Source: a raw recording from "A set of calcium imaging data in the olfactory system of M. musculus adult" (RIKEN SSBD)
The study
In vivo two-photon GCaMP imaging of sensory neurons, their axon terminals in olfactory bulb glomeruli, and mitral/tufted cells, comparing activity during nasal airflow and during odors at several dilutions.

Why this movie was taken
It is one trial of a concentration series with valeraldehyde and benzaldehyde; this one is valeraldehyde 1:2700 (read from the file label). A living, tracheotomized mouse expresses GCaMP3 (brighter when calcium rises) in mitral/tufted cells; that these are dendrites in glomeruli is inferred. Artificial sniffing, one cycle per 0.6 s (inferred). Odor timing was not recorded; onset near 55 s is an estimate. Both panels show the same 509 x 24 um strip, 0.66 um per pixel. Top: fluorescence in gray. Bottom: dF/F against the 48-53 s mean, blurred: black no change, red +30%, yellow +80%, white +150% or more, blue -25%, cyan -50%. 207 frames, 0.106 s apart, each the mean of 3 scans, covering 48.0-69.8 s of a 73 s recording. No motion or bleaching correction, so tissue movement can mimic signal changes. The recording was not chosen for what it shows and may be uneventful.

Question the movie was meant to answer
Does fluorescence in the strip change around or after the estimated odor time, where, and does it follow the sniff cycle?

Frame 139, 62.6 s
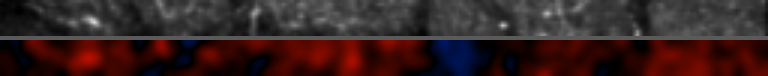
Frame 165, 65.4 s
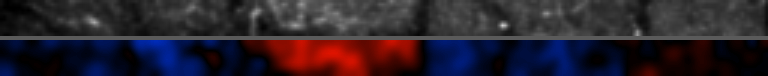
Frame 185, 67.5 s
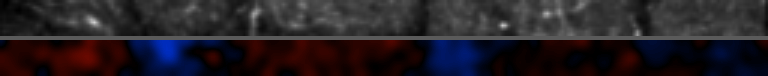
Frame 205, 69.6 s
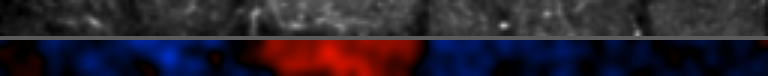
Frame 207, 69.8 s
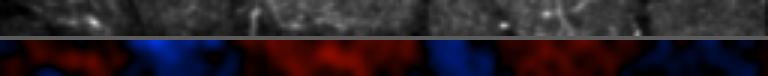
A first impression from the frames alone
A weaker odor responder stays elevated and keeps an enlarged airflow rhythm for about 8 s after odor. Frames: this territory is clearly above baseline from 62.6 s to 69.8 s with fixed borders, while the strong responders on both sides are below baseline. The notes give an average about 9-10% above baseline and a swing about three times the pre-odor one, without clear decay. Knowledge: this outlasts GCaMP3 decay, so residual sensor signal cannot explain it. Inference: a short odor may leave this glomerulus more excitable or less inhibited, a brief memory read out by airflow. Late-arriving odor residue on a very sensitive receptor is the main alternative. The notes say a weaker valeraldehyde trial lacked it.

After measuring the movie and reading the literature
One glomerulus stays active after the odor ends
In one trial, after a puff of valeraldehyde ended, one weakly responding smell-processing unit in a mouse's olfactory bulb stayed brighter for at least seven seconds and pulsed almost three times more strongly with the artificial breath, while its two strongest neighbours dipped below their starting level.

The cause was not testable: no repeat at this dose, no blank, no odor monitor, no sensory-terminal imaging. What is seen is one territory in one trial.

In valeraldehyde 1:2700, territory C, between the bright stalk and the central gap, stays above its pre-odor level to the end of the excerpt. Its per-sniff mean is +19% on the gray panel, about 9% on the offset-laden color panel. Its 1.67 Hz rhythm grows 2.76-fold. Decay is not detectable; a fall to zero slower than about 14.5 s is required. The rise ends at C's borders, strong responders A and B lie 12-16% below baseline, and airflow-driven E is unchanged. Motion and focus tests are negative, and neither frame averaging nor the excerpt could create a territory-bound rise.

C is at baseline after valeraldehyde 1:8100 and both weak benzaldehyde trials, and elevated but decaying after benzaldehyde 1:100. Across five movies, 10 of 25 territory-movies are elevated after odor, so after-responses are common in this strip.

The reader proposed greater excitability read out by airflow. In C the post-odor phase matches the pre-odor one, as that predicts. But C is the only 1 of 10 elevated territory-movies to keep its phase. All 10 end at 133-183 deg relative to the left-hand structure, and E inverts in 2 of 2 movies where its earlier rhythm can be measured. The rhythm itself grew in 7 of 10. C's ordinary phase already lies in that late range, and it stays there without any after-response, so C's phase cannot decide.

I slightly favor weak, persisting odor-related drive (50%) over a circuit change (43%). Against my choice: C does not decay, and A and B, which respond strongly at 1:8100, are below baseline, so plain uniform vapour fits poorly. A sensitive C is possible, since its first-sniff peaks are almost equal at the two doses. Simple disinhibition also falters: at 1:8100, A is suppressed more, B is not, and C is at baseline.

The nearest opened paper, PMC8059884, already reports prolonged post-odor glutamate signals on mitral/tufted dendrites; PMC13066794 reports seconds-long post-odor patterns with suppressed responders. What may be new is only the before/after comparison of sniff-rhythm size and phase, from single trials in one mouse. The likely source paper could not be read and may plot these trials.

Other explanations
1. The reader's idea, circuit excitability, disinhibition or persistent mitral/tufted activity read out by airflow (about 43%).
For: in C the post-odor phase equals the pre-odor phase (-87 +/- 2 vs -83 +/- 5 deg on the fixed clock) and differs from the odor phase (-59 +/- 5) (relative to the left-hand reference, 167 +/- 3, 169 +/- 8 and 188 +/- 10, a weaker separation); flat course; suppressed neighbours.
Against its 'enlarged airflow rhythm' form: 1 of 10 elevated territory-movies keeps its phase, and the rhythm grew beyond its pre-odor value in only 7 of 10 (E in benzaldehyde 1:8100 shrank, ratio 0.57; B was unclear in two). Against simple disinhibition: in valeraldehyde 1:8100, A is more suppressed (-17.7%) though B is not (-3.1%), and C stays at baseline.

2. Uniform residual vapour in the air line (part of the 50%, its weakest form).
Against: A and B fall to half by 61.8 and 61.6 s and then undershoot. For: in benzaldehyde B lasts until 64.5 s (1:8100) and 65.4 s (1:2700), later at the higher dose (two doses only).

3. Depth drift, motion, neuropil spill or baseline choice (about 4%): shift and focus tests negative, sharp border, neighbours move the other way.

4. Spontaneous slow fluctuation (about 2%): pre-odor SD 1.9% against +19%, and the rise continues from the odor response; no blank excludes it fully.

5. GCaMP3 decay (<1%): the same pixels rise and fall within each 0.6-s sniff.

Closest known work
Nearest opened: PMC8059884 (passages). Glutamate imaging on mitral/tufted dendrites shows 'prolonged increases that returned slowly to baseline after odorant offset', varying by glomerulus and odor, with dynamics that depend on concentration. Same: selective prolonged post-odor signal, there already present in the input. Different: other sensor; no comparison of sniff-rhythm size or phase before and after odor in the passages read. That comparison is what is left as possibly new.

PMC13066794 (passages): awake mice, GCaMP6f mitral/tufted glomeruli, 5-s odors; odor responders suppressed and others active for many seconds after offset; odor timing checked by photoionization detector. Same: seconds-long pattern with strong responders below baseline. Different: C also responds during odor; no sniff-phase analysis seen.

PMC13684750 (preprint, passages): nasal enzymes turn aldehydes into acids that excite glomeruli later; modelled metabolite accumulates over sniffs. Both odors here are aldehydes. Different: weak sniff modulation, no multi-second after-response in passages read, so it fits C's strong rhythm badly.

PMC7378796 (passages): sniff-locking without odor. Background.

Not opened: Patterson et al. 2013, odor afterimage (not in collection); Matsumoto et al. 2009, odor-induced persistent discharge of mitral cells (reference only). By title, close precedents.

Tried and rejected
- Motion and focus: negative in the main movie.
- Saturation, repeated frames: none that matter.
- Laser or global change: E flat, A and B fall while C rises.
- Averaging or excerpting: each frame averages 3 scans (0.106 s), about 5.7 frames per sniff, which blunts the rhythm equally before and after and cannot create a territory-bound rise. It is a single-plane strip, so no depth projection is described. The offset not being subtracted rescales dF/F but not the amplitude ratio. The excerpt ends at 69.8 of 73 s, so the end of the effect is not seen and 'about 8 s' is only a lower bound.
- Carry-over between trials: C's pre-odor rhythm is larger in valeraldehyde movies (4.2-4.9%) than benzaldehyde (1.1-2.5%), but baselines differ and trial order is only guessed.
- Free per-movie frequency fits (1.6615 to 1.678 Hz) misled phases; replaced by a fixed 1.6685 Hz clock and left-hand reference, steady within about 11 deg across offset in every movie. That reference is itself sniff-modulated tissue whose origin (calcium or movement) is unknown.
- Benzaldehyde 1:100 has a smaller pre-odor rhythm in C and E, so its phase comparisons are weak; one C shift there is only 99 +/- 15 to 133 +/- 5 deg.
- My earlier wording that F and E shift in all benzaldehyde movies is narrowed: E's inversion is testable in 2; F shifts 102 and 87 deg in those and 45 deg in 1:100.

